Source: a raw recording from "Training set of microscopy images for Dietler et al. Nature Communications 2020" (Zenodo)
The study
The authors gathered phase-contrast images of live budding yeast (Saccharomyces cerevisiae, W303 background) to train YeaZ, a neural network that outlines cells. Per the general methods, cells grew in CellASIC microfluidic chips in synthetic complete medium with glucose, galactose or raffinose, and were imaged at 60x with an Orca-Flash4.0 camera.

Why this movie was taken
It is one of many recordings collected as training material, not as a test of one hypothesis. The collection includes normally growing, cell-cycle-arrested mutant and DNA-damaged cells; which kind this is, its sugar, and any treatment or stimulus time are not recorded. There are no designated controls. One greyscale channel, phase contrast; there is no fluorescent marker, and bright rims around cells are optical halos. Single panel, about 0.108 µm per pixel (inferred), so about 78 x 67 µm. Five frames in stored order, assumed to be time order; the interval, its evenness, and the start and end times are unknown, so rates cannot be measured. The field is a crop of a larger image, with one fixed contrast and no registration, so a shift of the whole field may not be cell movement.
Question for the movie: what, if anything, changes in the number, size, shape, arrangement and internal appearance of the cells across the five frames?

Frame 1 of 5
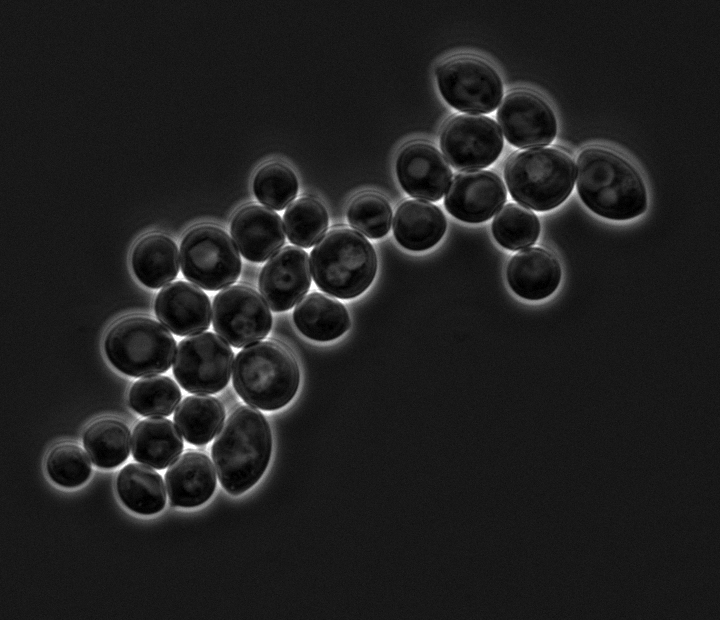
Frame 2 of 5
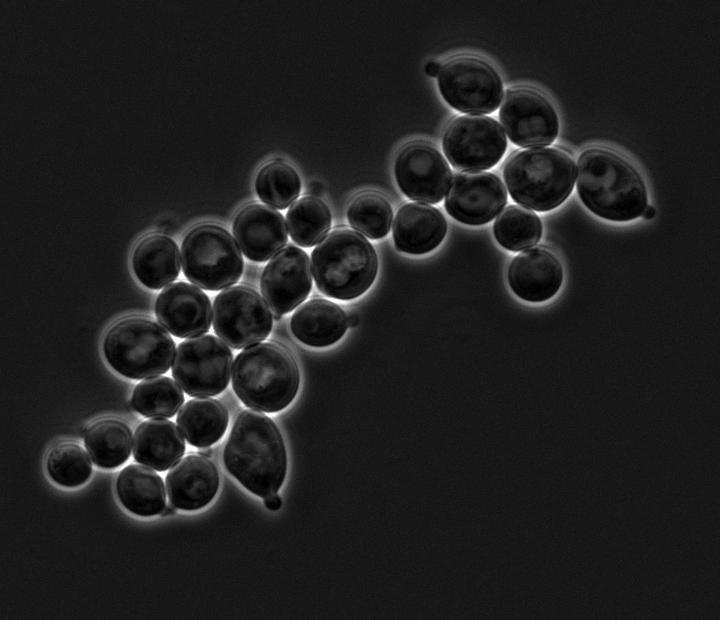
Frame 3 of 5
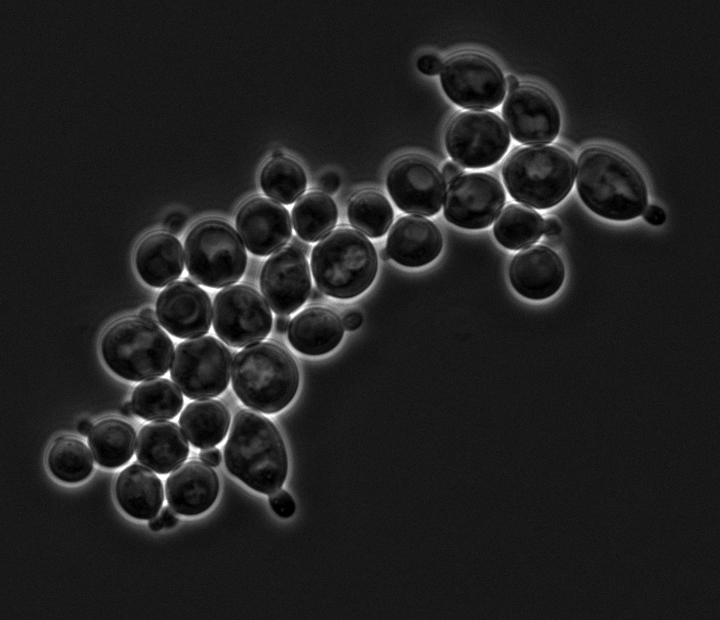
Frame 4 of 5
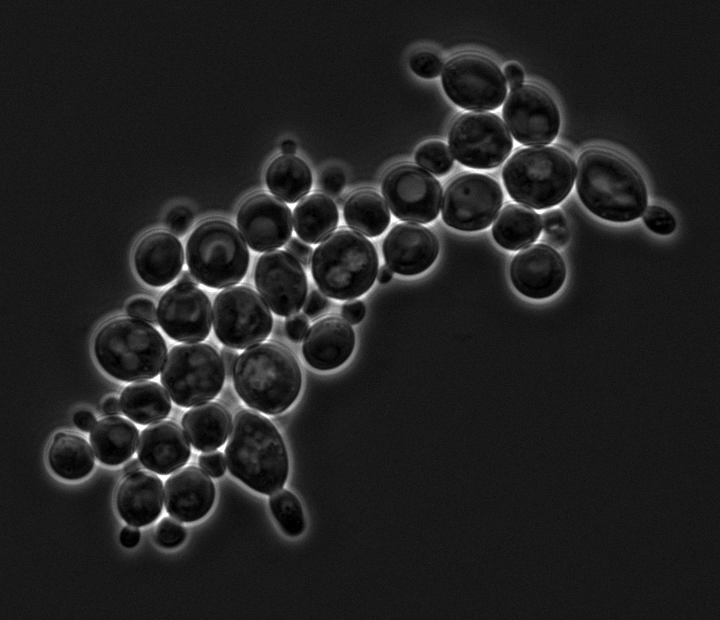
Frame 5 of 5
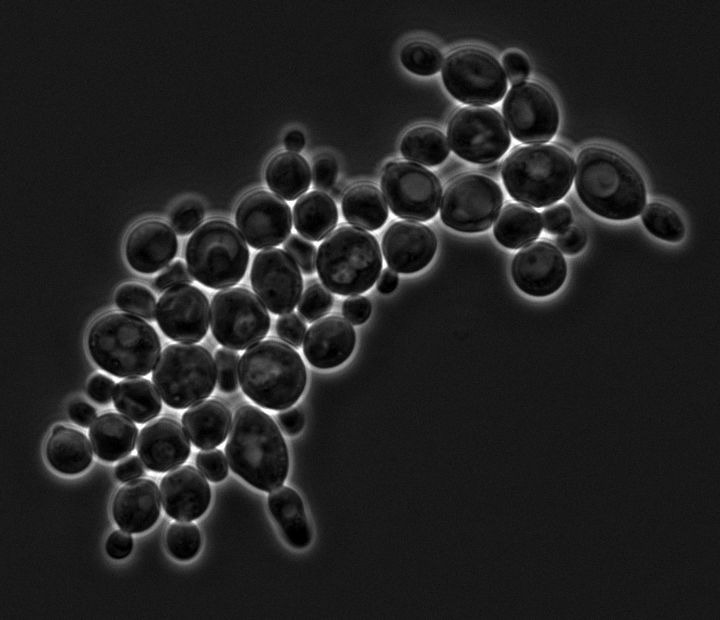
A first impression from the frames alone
A colony with no clear buds enters budding as a wave. Frame 1 shows 32 cells with no unmistakable bud. Clear buds appear in frame 2, at least half the cells seem budded by frame 3, and about 25 buds are recognisable by frame 5. A freely cycling colony normally holds many budded cells, so a colony this uniform was probably held before Start and then released, by restored G1 cyclin, pheromone washout or nutrient return. Cells starting as late as frames 4 and 5 show that synchrony is partial. The background records no arrest or release.

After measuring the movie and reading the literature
Unbudded yeast colony buds almost in unison
A patch of 32 large yeast cells starts with no clear buds and shows about 25 four frames later, and a neighbouring patch does the same, as expected if cells had been held just before committing to divide and then released, although the recording does not say so.

Yeast show their place in the cell cycle by their bud: none before Start, small soon after, large before division. A freely growing colony mixes all of these. Here 0 of 32 cells has a clear bud in frame 1, although at least three have a pointed corner where a bud soon stands. Clear buds, marked by eye, then number 7, 20, 23 and 25. An unseeded count of small dark objects also rises, 1, 0, 6, 15, 15, but depends on threshold and nearly fails at stricter ones. Buds were not assigned to mothers. The first reader's description holds; the cause is untested.

First, what could not be tested. There is no strain, medium record, interval, earlier frame, focal stack or cell-cycle marker, and no asynchronous control. The authors' choice of five frames and of this crop could favour a striking moment, and one focal plane could hide some buds. No averaging or projection is recorded. Drift and exposure do not produce the wave.

A second crop of about 30 cells goes from one tiny bud and one tip to about 27 buds. A pair also buds, while another pair never does. Matching shifts show that all are one field, so this is one experiment, not several. Buds grow in small steps, such as 2.1, 4.2, 6.9 and 11.9 square micrometres, so the movie probably covers less than one budded period; ordinary growth filmed slowly is unlikely.

Original cells average 27.6 square micrometres, against a published wild-type mean of 16.3. That fits growth during a hold before Start. Against it, the published mean includes buds, our pixel size is inferred, the smallest cells are about 16, and mothers hardly enlarge during the movie. Onset is also spread over several frames. The source set contains clnΔ-arrested cells, and the paper uses cln1-3Δ MET3pr-CLN2 cells. It excludes pheromone-arrested shapes. I put release from a hold at about 80%, and the Cln2 version at about 58%. Return of nutrients remains a real rival.

The nearest opened paper is PMC2194624: cln1,2,3 MET3-CLN2 colonies in a flow cell bud coherently when Cln2 is pulsed, and become larger with a slow clock. PMC2797597 shows that some cells stay blocked after weak pulses, and PMC13721752 shows light-driven release. Nothing here is established as new. The wave is real in this field and is most simply a known synchronisation, recorded as training material.

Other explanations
Nutrient return or recovery after loading: about 17%. For: could give the same wave and the loose spread. Against: packed flat colonies and large cells, whereas starved G1 cells are usually small (general knowledge). Not excluded.
Pheromone washout: about 5%. For: same wave; two or three cells are pear-shaped. Against: no general shmoo shape; the paper calls pheromone-arrested shapes 'not included in our training set'.
(These two are part of the 80% for a pre-Start hold.)
Release from another block one cycle earlier, for example cdc20: about 7%. For: listed among the strains. Against: no large-budded cells in frame 1; the earlier history is unseen.
Natural synchrony of clones: about 5%. For: patches may be clonal. Against: two larger crops with about 30 cells each; wild-type colonies are reported asynchronous.
Steady growth with a long interval: about 3%. Against: buds grow by small steps, and a long interval does not explain an unbudded frame 1.
Hidden buds or undivided pairs in frame 1: about 5% as a full account. For: one focal plane; buds above or below, or touching mother-bud pairs, could be missed, and crop 3 may be such a pair. Against: new buds appear from nothing at visible edges in patches all over the field.

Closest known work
PMC2194624 (opened, passages), the nearest: cln1,2,3 MET3pr-CLN2 colonies in a microfluidic flow cell are held by methionine and bud coherently after a pulse without it, unlike asynchronous wild type, and grow larger at a slow clock. Same: colony-wide near-simultaneous budding of enlarged cells. Differs: known strain, clock and markers there. Left as new: nothing established.
PMC2797597 (opened, passages): same strain type; after short Cln2 pulses some cells bud and others stay blocked. Differs: controlled pulses and Whi5 reporter.
PMC13721752 (opened, passages): light-controlled Cln2, unbudded arrest (98% after 180 min) and synchronous release. Differs: optogenetic, liquid cultures for synchrony.
PMC4016136 (not opened; abstract start): model of colonies synchronised by periodic MET3-driven CLN2.
PMC7665014 (opened): source; clnΔ cells in the set, no release reported.

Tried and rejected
Hidden buds in two gaps of frame 1: patches do not develop. Drift, saturation, repeated frames: do not explain the wave. Long-interval reading: disfavoured by stepwise bud growth. Radial sizing failed for the elongated bottom bud (6.4 after 10.9 um2), not used. Unseeded counting: same direction at threshold 45, nearly fails at 55 and 65. Outside reference movie: not in the list. Searches for related arrest-release work gave nothing closer.

